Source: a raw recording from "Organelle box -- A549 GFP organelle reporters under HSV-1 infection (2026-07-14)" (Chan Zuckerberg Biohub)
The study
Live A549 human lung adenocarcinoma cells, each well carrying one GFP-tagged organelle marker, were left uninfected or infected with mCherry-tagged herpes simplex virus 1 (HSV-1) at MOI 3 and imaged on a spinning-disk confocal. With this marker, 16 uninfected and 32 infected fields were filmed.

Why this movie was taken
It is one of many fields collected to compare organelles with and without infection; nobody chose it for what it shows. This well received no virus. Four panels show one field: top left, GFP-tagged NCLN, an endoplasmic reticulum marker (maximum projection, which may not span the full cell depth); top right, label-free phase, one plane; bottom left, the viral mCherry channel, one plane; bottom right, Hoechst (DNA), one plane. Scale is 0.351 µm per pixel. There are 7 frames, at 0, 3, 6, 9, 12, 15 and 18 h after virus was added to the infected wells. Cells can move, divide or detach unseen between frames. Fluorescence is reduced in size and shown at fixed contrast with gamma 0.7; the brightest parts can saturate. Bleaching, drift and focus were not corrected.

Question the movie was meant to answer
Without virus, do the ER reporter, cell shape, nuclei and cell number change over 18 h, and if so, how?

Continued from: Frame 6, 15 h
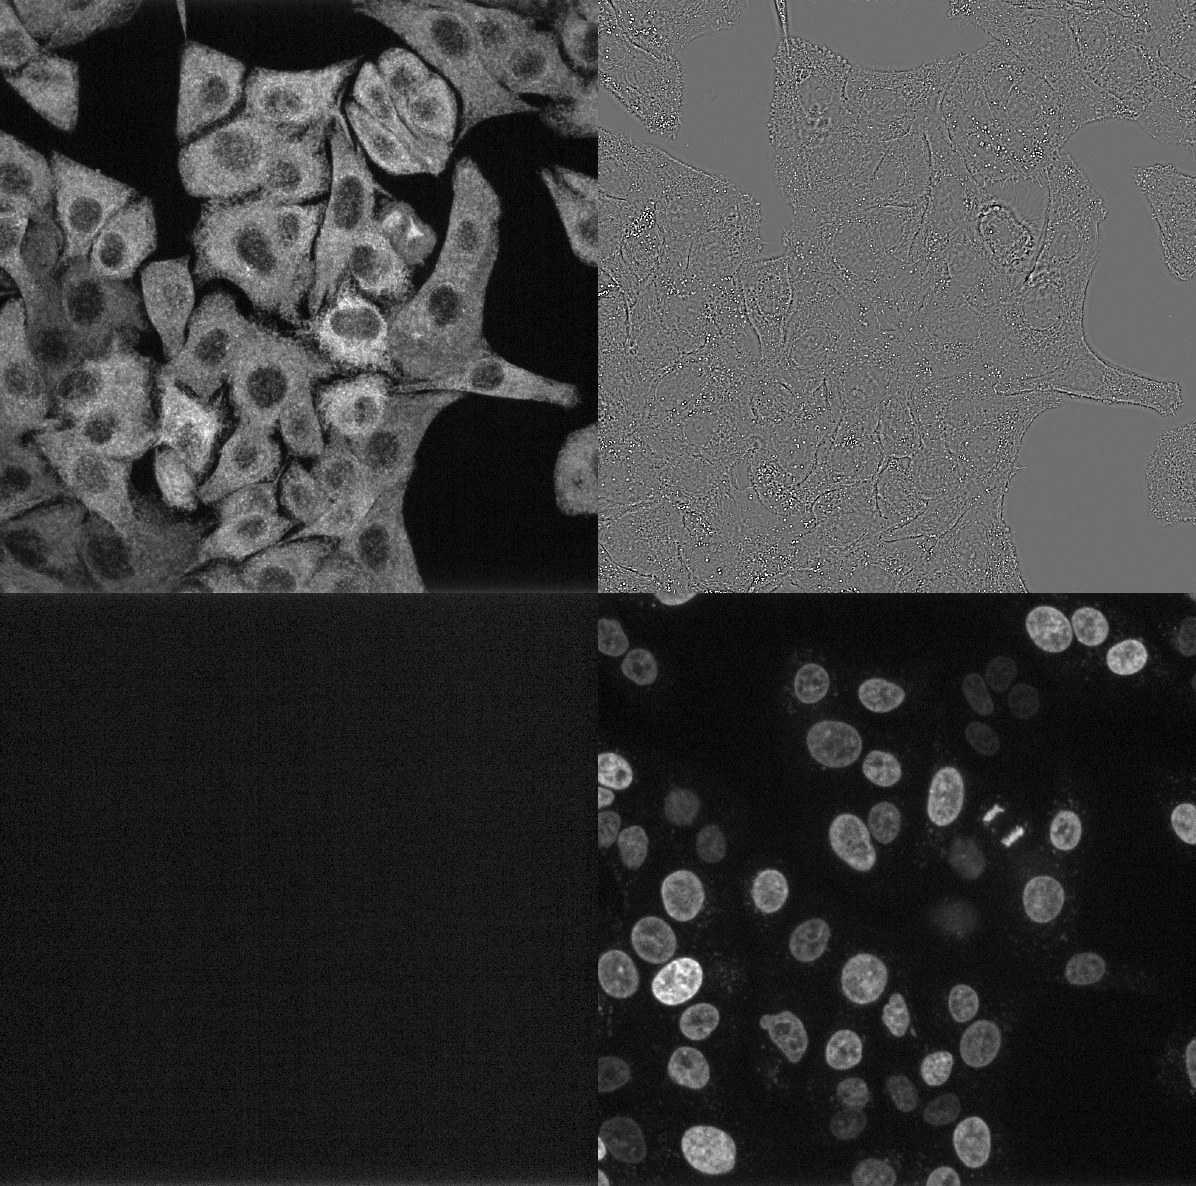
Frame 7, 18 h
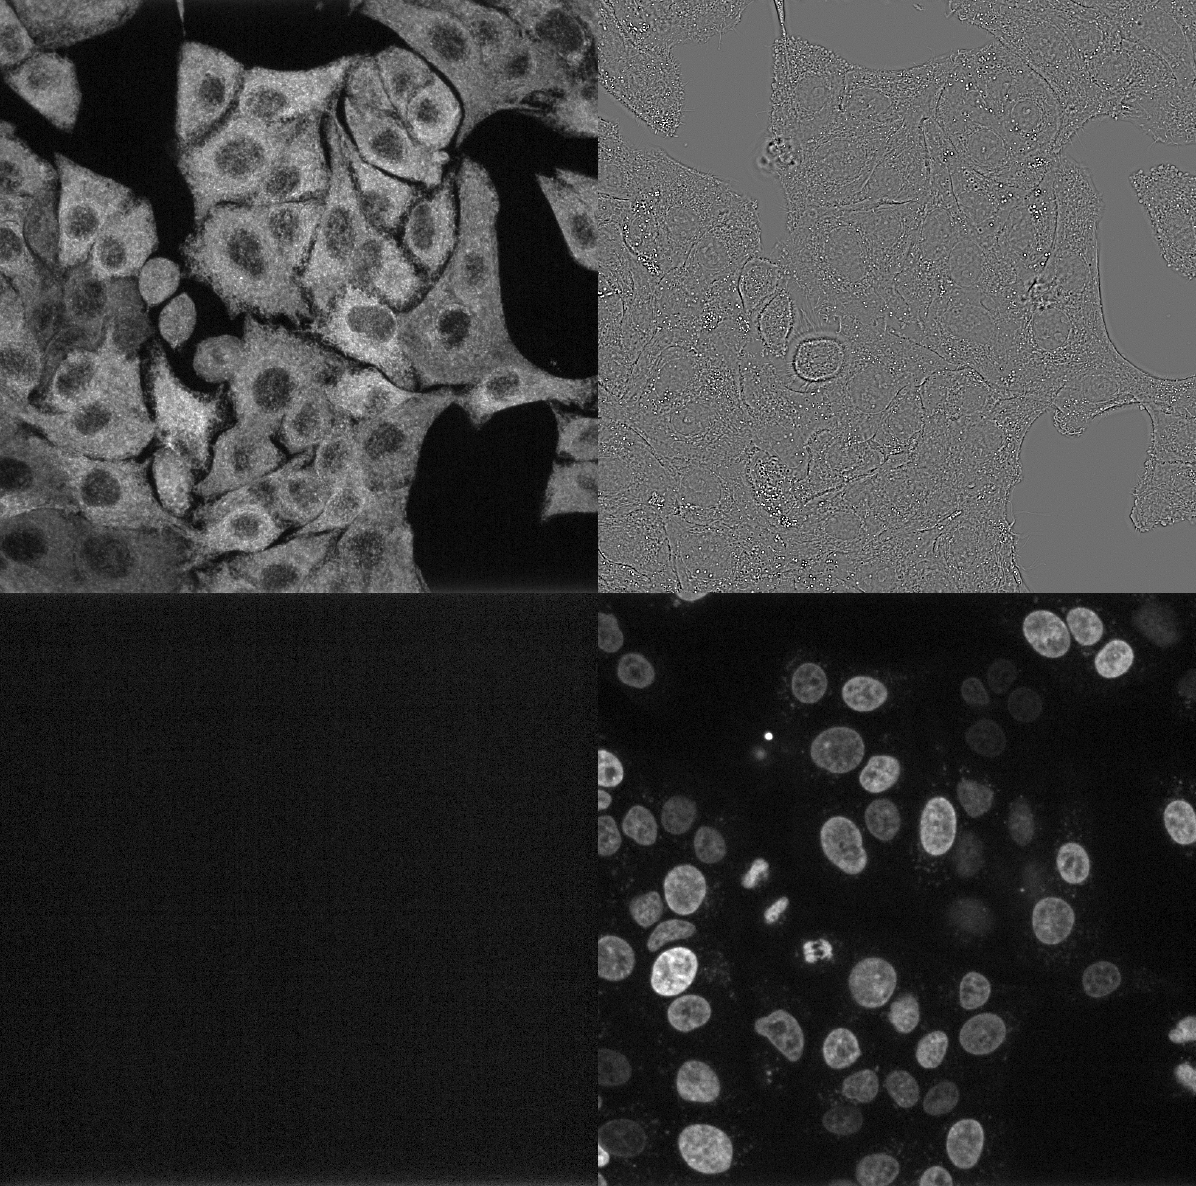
The uninfected culture is still dividing at 18 h. The anaphase cell in the upper island has become two daughters with interphase nuclei, already flattened enough to fill most of the gap, which supports local retreat over injury. Between the islands, one narrow cell has become two small rounded daughters with compact DNA, consistent with telophase or very early G1. Its neighbour has rounded up with two parallel chromosome masses about 5 to 6 µm apart, still joined by strands, so it is probably entering anaphase, although a tilted prometaphase ring could look similar. A cell at the far right edge has also divided, and another in the left island probably has.

The spindle-shaped daughter now bridges to that right-hand pair, probably by protrusion. A granular body with a bright DNA speck lies at the left edge of the upper island; it is probably the upper remnant first seen as a sphere, passively carried about 60 µm across the island since 3 h, so it does not mark a new death.

Over 18 h, cells became more numerous despite occasional death. NCLN changed mainly with mitosis and spreading, with no lasting culture-wide ER reorganisation. mCherry stays empty.

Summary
These uninfected A549 cells maintained a growing epithelial sheet: they spread, rounded to divide, shared their ER between daughters and flattened again. NCLN filled the cytoplasm around nuclei throughout. A cell in mitosis at 0 h had two interphase daughters by 3 h. By 6 h, one cell had become granular fragments, probably by apoptosis; an older remnant was probably carried across the upper island until 18 h. At 9 h, one cell was in probable prometaphase and another pair in late division. Both had completed division by 12 h, and the late pair had flattened. At 15 h, an anaphase cell separated two bars of chromosomes, and its withdrawal helped open a gap; its daughters largely refilled it by 18 h. Three divisions in the lower island probably finished unseen between 12 and 15 h. At 18 h, more cells were dividing and protrusions linked formerly separate groups. Visible nuclei rose from about 44 to about 65, including those cut by the field edge, and cell cover from about 47% to 74%; migration and focus affect both. mCherry stayed empty.

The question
Partly answered. Cell number rose clearly (0 versus 18 h), about 1.5-fold, with directly supported divisions at 0–3, 6–12 and 15–18 h, although deaths, migration and field edges prevent an exact growth rate. Cell shape changed through spreading, elongation and mitotic rounding, and the islands merged. Most nuclei remained smooth ovals apart from mitosis, dying remnants and one irregular nucleus that grew steadily more compact. The ER reporter changed locally with rounding and respreading, without a lasting culture-wide redistribution. Its median brightness within cells fell by about a fifth, and two sister control fields dimmed by about 24–29%; bleaching, thinner spread cells and lower reporter abundance cannot be separated. The brightest puncta fell about a quarter by 3 h, recovered at 6 h and were sparser again from 9 h, which focus, handling or general dimming could explain. Tubule structure remains unresolved, and this is one of 16 control fields.

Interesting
1. A cohesive, Hoechst-dim cluster. Two cells became four by 9 h, staying together with dim nuclei to 18 h. The nuclei are as sharply outlined as bright ones in focus, so an out-of-plane position is unlikely and weak dye retention more likely. Other work sorted about 6% of A549 cells as a verapamil-sensitive, Hoechst-low population enriched in ABCG2 mRNA (PMC6000669). I am fairly sure of the pattern, not its cause. Hoechst staining with an ABCG2 inhibitor, alongside an independent DNA dye, would test this.

2. A possible failed chromosome partition. The lobed-nucleus cell never visibly divides, and the ER-bright cell beside it shows only DNA specks in the sampled frames. One sister may have received nearly all the chromatin, but the irregular nucleus holds no excess Hoechst signal in its plane, which gives that idea no support, and the missing nucleus may be out of plane. Confidence is low; z-stacks, DNA-content measurement, lamin staining and earlier tracking would test it.

3. Persistent differences in NCLN brightness. A dim patch in the left island stays at about 0.5–0.6 of the field median and the bright lower pair at about 1.6–2.3 times it through 18 h. Stable expression differences could be inherited, though thickness contributes. Confidence is moderate for persistence, low for inheritance. Lineage tracking with volume-normalised GFP and an independent ER stain would test this.

